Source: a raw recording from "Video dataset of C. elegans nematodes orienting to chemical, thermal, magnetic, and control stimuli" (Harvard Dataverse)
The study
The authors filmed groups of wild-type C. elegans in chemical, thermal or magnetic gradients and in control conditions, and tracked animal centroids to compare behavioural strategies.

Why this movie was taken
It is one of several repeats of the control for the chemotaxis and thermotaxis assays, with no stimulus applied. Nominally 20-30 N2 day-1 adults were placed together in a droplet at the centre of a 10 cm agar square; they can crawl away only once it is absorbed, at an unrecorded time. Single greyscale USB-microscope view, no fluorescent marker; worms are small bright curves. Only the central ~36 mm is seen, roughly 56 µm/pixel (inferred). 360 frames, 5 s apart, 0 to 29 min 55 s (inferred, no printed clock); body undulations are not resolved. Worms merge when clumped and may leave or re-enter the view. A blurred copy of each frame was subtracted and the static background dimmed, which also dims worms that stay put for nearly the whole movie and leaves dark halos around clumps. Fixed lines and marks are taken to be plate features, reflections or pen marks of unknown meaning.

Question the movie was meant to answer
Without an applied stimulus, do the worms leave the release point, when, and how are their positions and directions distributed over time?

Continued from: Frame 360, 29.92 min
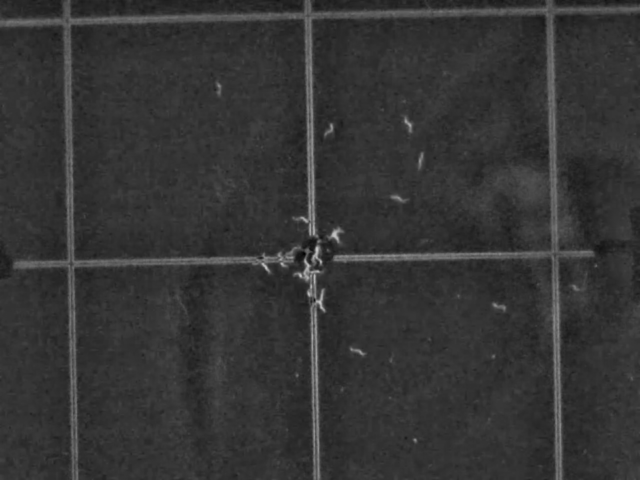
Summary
Each worm propels itself with body-wall muscle, while its neurons set how often and how sharply it turns. Reversals, omega turns and gradual curving therefore shape where fast crawling carries it. From 0 to about 18 min most worms stayed in a dense clump, probably held by residual liquid, though the hold was leaky. Up to six were out at once, some ranged 13 to 16 mm, and most crawled back; near 6.5 min several visibly rejoined, and no free worm was visible at 10.67 min. The clump opened and re-closed repeatedly, then broke up around its whole edge between 18.59 and 19.42 min and did not re-form as a dense block, which fits the last free liquid soaking in. From 20 to 27 min worms shuttled out and back, often near 0.2 mm/s, while central bodies linked and separated. Two worms made smooth loops out to 11 and 13 mm on the left and came home in about two minutes each. One worm left the top of the view by 27.09 min; one re-entered there by 28.50 min. By 29.50 min roughly fifteen were more than 3 mm out, but at 29.92 min long runs were curving home and more than half of the worm material was within 2.5 mm. Crawling speed did not limit range. Turning contributes, but is probably not enough: random walks built from the free worms' own steps and turns would leave only a few per cent that close, so something at the release point probably also holds or recalls worms.

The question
Partly answered. Worms do leave without a stimulus: three were already out at 0.00 min, few were free at 13.17 min, and general release began near 19 min. Timing varies: of three other control repeats, one already had about ten worms out at the start, one released few before 6 min, and all three still had worms clustered at the release point at 24 min. The 24.09, 27.92 and 29.92 min frames show growing spread, with the group still centred on the release point. Headings varied and returns were common. Right or upper-right excesses dissolved but recurred (5.67, 22.50, 29.17 min), and seven of eight distant singles were on the right at the end. About 70% of detected free worms were on the right after 19.5 min, but distant worms on the left have roughly half the contrast and are undercounted. In the last two minutes of the repeats the right side held 38 to 58%. I therefore cannot establish bias or exclude a weak one. Only about 11 minutes follow release, identities are lost on contact, and worms leave the view.

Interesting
First, worms often returned to the release point, sometimes on smooth arcs without visible stops (25.0 to 26.84 and 29.92 min). Curved bending could suffice for single loops, and the free worms' turns show no clear homeward bias, but the crowd that stays needs more. Moisture, contact or worm-derived cues could act; N2 hermaphrodites are attracted to indole ascarosides with or without food (PMC3254649). The returns are fairly certain, attraction is not. Test single worms, dry release, worm-conditioned spots, and *daf-22* animals, which lack these signals.

Second, worms that met often parted with one outward and one inward (24.25, 27.92, 29.50 min). Touch might trigger reversals, but they may simply have passed; my confidence is low. Film at higher magnification and speed. Head-on touch is sensed mainly by ASH and FLP neurons, whereas *mec-4* serves gentle body touch (PMC3145979), so compare loss of each.

Third, the clump opened and re-closed several times before 19 min (for example 9.42 to about 11.8 min). Worm pushing may compete with capillarity, or contact may draw animals back. The cycles are clear, the cause is not. Vary droplet volume and agar dryness, image the liquid edge, and add immobilised worms to separate capillarity from behaviour.

